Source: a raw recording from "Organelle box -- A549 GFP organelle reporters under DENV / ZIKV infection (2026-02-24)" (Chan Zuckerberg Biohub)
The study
Live A549 human lung adenocarcinoma cells, each well carrying one GFP-tagged organelle marker, were imaged in 3D every 6 hours on a spinning-disk confocal in four conditions: two uninfected wells, one with dengue virus and one with Zika virus. The collection allows organelles and cell shape to be compared with and without infection.

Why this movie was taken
It is one of 18 uninfected control fields with this marker, from well A1; nobody chose it for what it shows. Left: GFP-tagged MAP4, a marker for microtubules, as the archive's maximum projection, which may not span the cells' whole depth (gamma 0.7; the brightest parts can saturate). Right: label-free phase of the same field, one plane, reconstructed from brightfield. Four frames, at 0, 6, 12 and 18 h after the first; in infected wells, filming began a few hours after virus was added. 0.352 µm per pixel, so each panel is about 210 µm wide. There is no nuclear or infection marker. Cells can move, divide or detach unseen between frames, and bleaching, drift and focus are not corrected. Fields of one well may overlap and are not independent replicates.

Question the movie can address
Without virus, what do the MAP4-labelled microtubules and the cells look like over 18 h, and does anything change?

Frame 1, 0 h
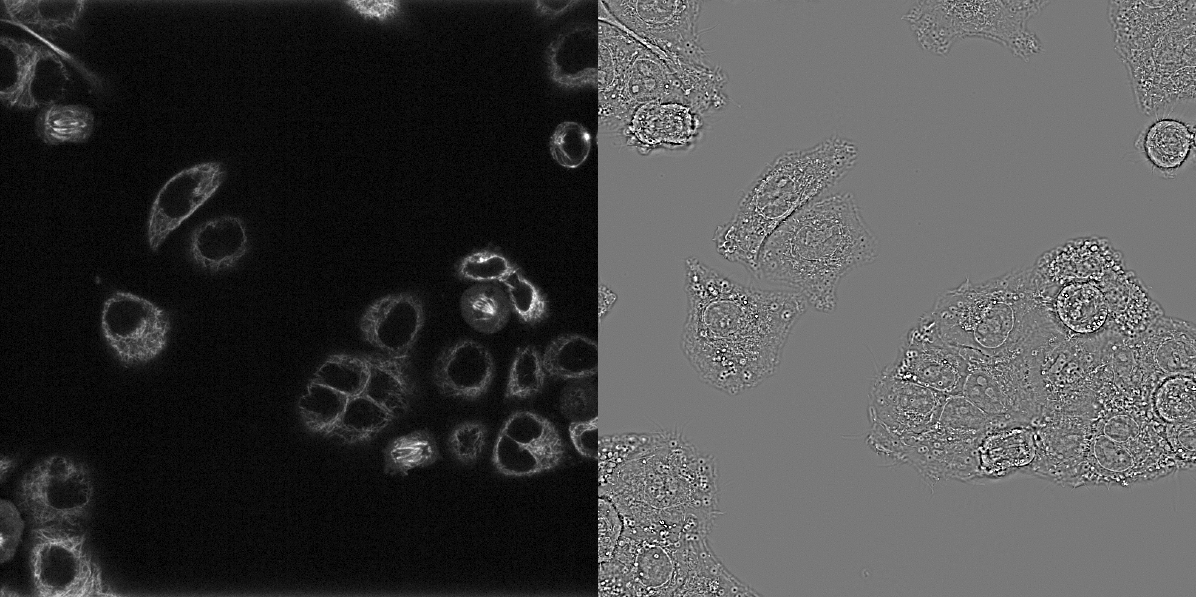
These A549 cells form small epithelial islands on open substrate, and each cell shapes, supplies and divides itself with microtubules. MAP4 binds along the microtubule lattice and, from other work, stabilises it against disassembly (PMC12830715), so the GFP signal reports mainly polymer plus a diffuse unbound pool. In other cells, Zika builds a microtubule cage around its replication site (PMC8699624), and both Zika and dengue gather vimentin filaments into cages (PMC12968617). This uninfected field shows what growth, division and time in culture do on their own.

At the start the population is proliferating, with cells covering a little under half of the substrate. Most are in interphase, with filament meshes caging dark, MAP4-free nuclei. The phase image shows flat cytoplasm reaching well beyond many cages; the projection may miss microtubules in that thin layer. Several cells have traded the mesh for a spindle: one rounded cell in the island holds a compact spindle in a diffuse haze, probably unbound MAP4, while another at the island's lower border and one at upper left are elongated and carry thick parallel bundles, perhaps in anaphase. Two more rounded, hazy cells are cut by the field's edges and are probably mitotic too. A rounded cell at upper right instead has a clear nuclear space, cortical bundles and a bright spot where it meets a neighbour, probably a new daughter with its midbody.

One cell holds two nuclei inside one MAP4 outline, divided by a thin microtubule strand, so it is probably binucleate. A cluster of four nuclear spaces is instead four tightly packed neighbours, since phase shows borders between them. MAP4 level varies between cells, so brightness alone will be a weak measure of change.

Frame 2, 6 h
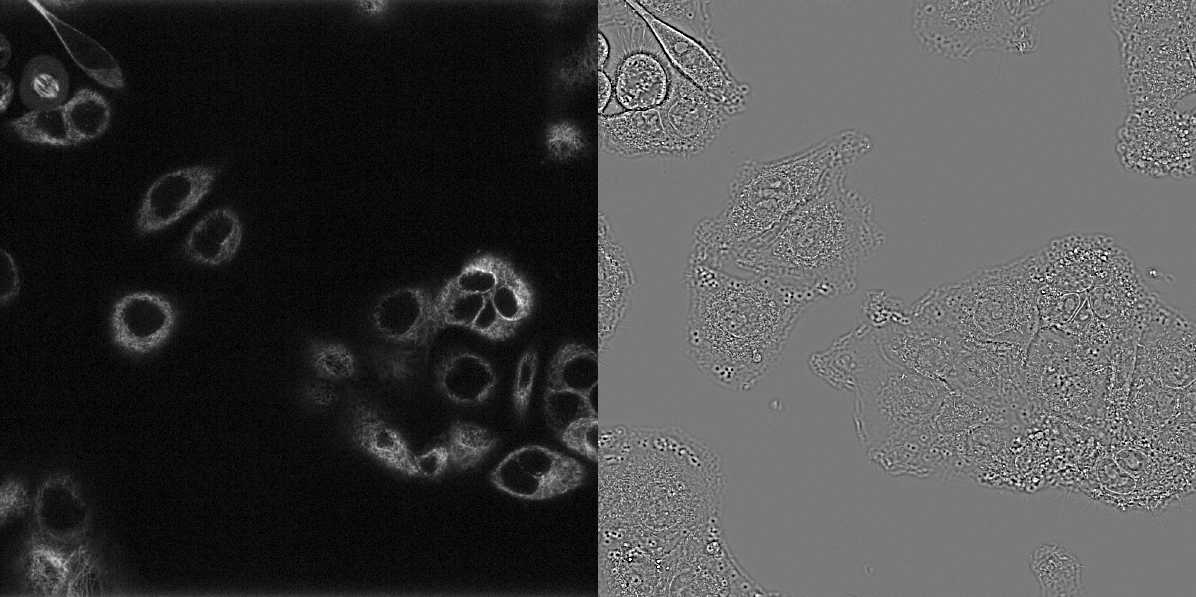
The cells caught in mitosis have left it, and interphase arrays stand in their places, so microtubules and their MAP4 evidently went back into cytoplasmic networks within six hours. Beside the two bright cells at the island's top, the round spindle-bearing cell is gone and two extra nuclear spaces sit in the cluster, most simply its daughters. The cells with parallel bundles have likewise given way to mesh-filled cells, probably daughter pairs, though the divisions happened between frames. The rounded cell at upper right, probably a new daughter at 0 h, is gone too, and a flat cell with a microtubule mesh lies at its site. Division continues: at upper left a newly rounded cell holds a compact spindle in diffuse MAP4, with two more rounded cells partly in view beside it. Next to them a narrow, tapering cell with visible nucleoli, so in interphase, is filled with smooth MAP4 and has a bright microtubule bundle along its tail; a smooth haze is therefore not unique to mitosis.

The cell with two nuclear spaces keeps one shared MAP4 outline while the strand between them fades, and phase shows two nuclear outlines pressed together, favouring a binucleate cell over two neighbours. The four-cell cluster has lost its clear cages, leaving faint patches of mesh, but phase shows intact cells there, now further apart, and a new protrusion beyond the island's edge. Spreading explains this better than microtubule loss; a field-wide focus shift alone is less likely, because nearby cages stay sharp.

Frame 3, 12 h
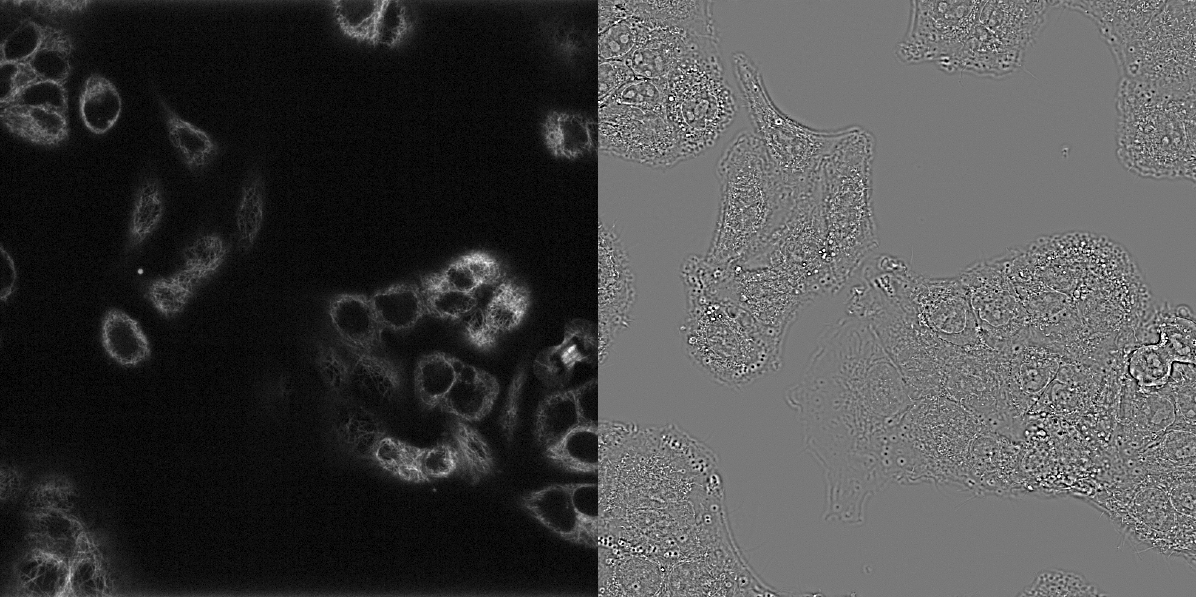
The island goes on dividing and spreading without virus, and cells now cover about 60% of the substrate, up from about 44% at the start. At its right side, a cell is in late anaphase or telophase: its microtubules form a dense block of parallel bundles, the central spindle, between two dark zones that are probably the separated chromosomes, while phase shows a rounded, pinched pair of lobes. Such bundles are known to help position the furrow and complete cytokinesis (PMC4557309). The rounded mitotic cell at upper left has gone, and interphase cages crowd its site, probably including its daughters. In the island's middle, two cages now sit where one round one was, with a border between them in phase, so that cell probably divided unseen, although a neighbour could have moved in. One of the two has small MAP4-free compartments beside its main nuclear space, perhaps micronuclei, nuclear lobes or vacuoles.

The small three-cell group now has six cells. One is tailed and may be the tapering cell of the upper-left island, which would have migrated roughly 45 µm; unseen divisions could supply others. The group's margin now touches the large island. That island has pushed out a broad, thin sheet with almost no MAP4 signal, supporting the idea that the projection misses thin lamellae. Mesh crosses nuclear spaces in the bright cluster while cages elsewhere in the island stay clear, which suggests a local change in cell height more than remodelling or a field-wide focus shift.

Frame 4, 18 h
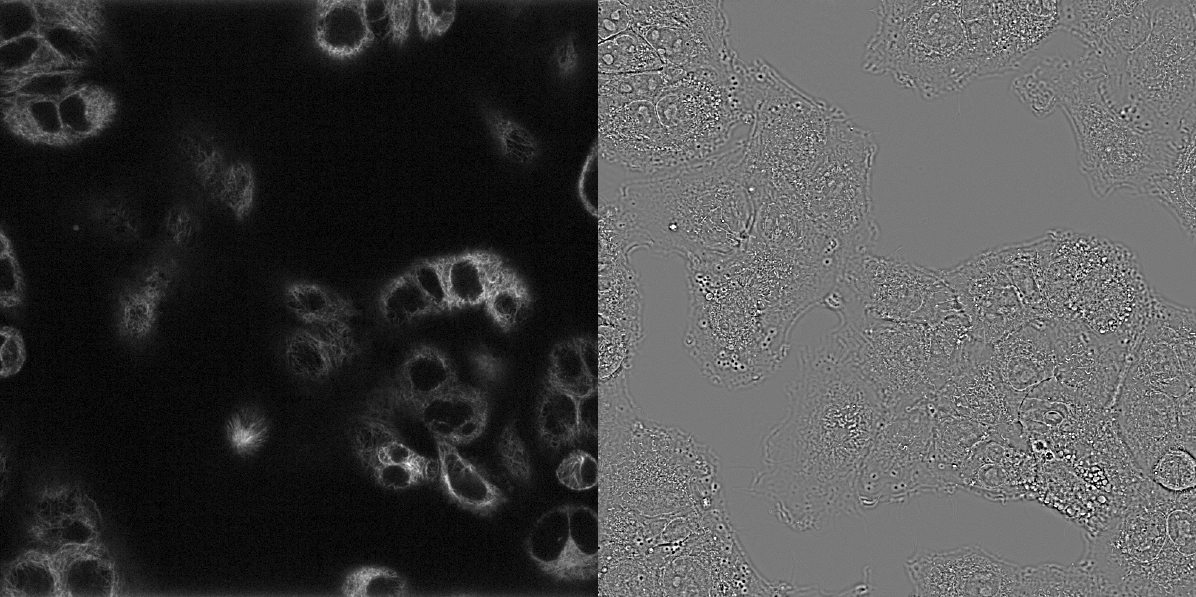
Without virus the cells keep an intact microtubule network while their islands join, and cells cover about three quarters of the substrate, up from about 60% six hours earlier. The telophase cell at the large island's right side has given way to interphase cages, probably including its daughters. Just below is a newly rounded cell in phase, but its microtubules form a rim and curved bundles beside a clear nuclear space, with neither spindle nor haze. It resembles the rounded cell at upper right at 0 h, so a recently divided daughter is at least as likely as a cell entering mitosis. The small group, already touching the large island at 12 h, has flattened and now meets the upper-left island as well, bridging the two; its cages have become faint mesh, as expected if spreading takes microtubules out of the imaged depth.

In the thin sheet, which was nearly MAP4-free, microtubules now radiate from one focus over about 14 µm. Phase shows a flat, granular cell there, its granules radially arranged, so this is more likely a centrosomal array coming into view than a mitotic aster, though an abnormal spindle is possible.

Clear nuclear spaces are back in part of the bright cluster, so whatever filled them was reversible, consistent with a change in cell height. One mid-island cell has small compartments beside its main nuclear space, and if it is the cell that had them at 12 h they have lasted six hours; nuclear lobes, micronuclei or vacuoles all fit, and such irregularities need no infection.

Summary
A549 cells use one microtubule system for two jobs: an interphase mesh that shapes and supplies the cell, and a spindle that divides it. MAP4 marks both. At 0 h most cells had a mesh caging a MAP4-free nucleus, while a few at the islands' edges or within them carried spindles or thick parallel bundles. By 6 h interphase arrays, probably the daughters', had replaced these, and a new spindle had formed in the upper-left island. At 12 h a cell at the large island's right side was in late anaphase or telophase, with a dense central spindle between two dark chromosome zones. By 18 h cages occupied its site and another cell nearby was rounded, though without a spindle. Meanwhile cells spread from about 44% to 76% of the field. The small group, three cells at 6 h and six at 12 h, touched the large island by 12 h and bridged it to the upper-left one by 18 h. As cells flattened, their meshes grew faint, most simply because thin cytoplasm lies partly outside the imaged depth.

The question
Partly answered. Without virus, interphase cells keep a filament mesh around clear nuclear spaces in all four frames; there is no field-wide collapse or bundling, and total MAP4 signal does not fall. What changes is the cell cycle (spindles at 0 and 6 h, central spindle at 12 h), crowding, and cell spreading with islands joining (12 and 18 h). Cages fade in the four-cell cluster at the large island's edge and in the small group; in the bright cluster they fill with mesh at 12 h and partly clear by 18 h. Other cages stay sharp in the same frames, so local cell height explains this better than a field-wide focus shift, and remodelling is not excluded. Two other uninfected fields, one from the second well, also keep their cages, divide and fill in. Six-hour gaps hide the divisions themselves, the projection misses thin regions, and so few fields cannot give rates.

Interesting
1. Spindle-bearing cells at 0 and 6 h fill with smooth MAP4 haze that most interphase cells lack. Mitotic phosphorylation is known to weaken MAP4's binding to microtubules (PMC12830715), so this may be released protein. The haze is clear, but the cause is less certain: a narrow, tapering interphase cell at 6 h is as bright and smooth, so cell thickness or unresolved filaments may contribute. Test: FRAP and volume-corrected intensity, with a tubulin co-label.

2. At 18 h microtubules radiate from one focus in a flat, granular cell whose region was nearly MAP4-free at 12 h. It could be a centrosomal array, newly in view or newly strengthened, or an abnormal monopolar spindle. I favour the first, with low confidence. Test: the full z-stack, with centrosome and DNA markers.

3. A cell at the large island's lower right has two nuclei in one MAP4 outline, split by a strand, at 0 and 6 h; a similar pair lies about 25 µm away, at the field's edge, at 12 h and nearby at 18 h. If it is one cell, it may be binucleate and not dividing; identity is uncertain. Test: DNA and membrane labels with frequent imaging.

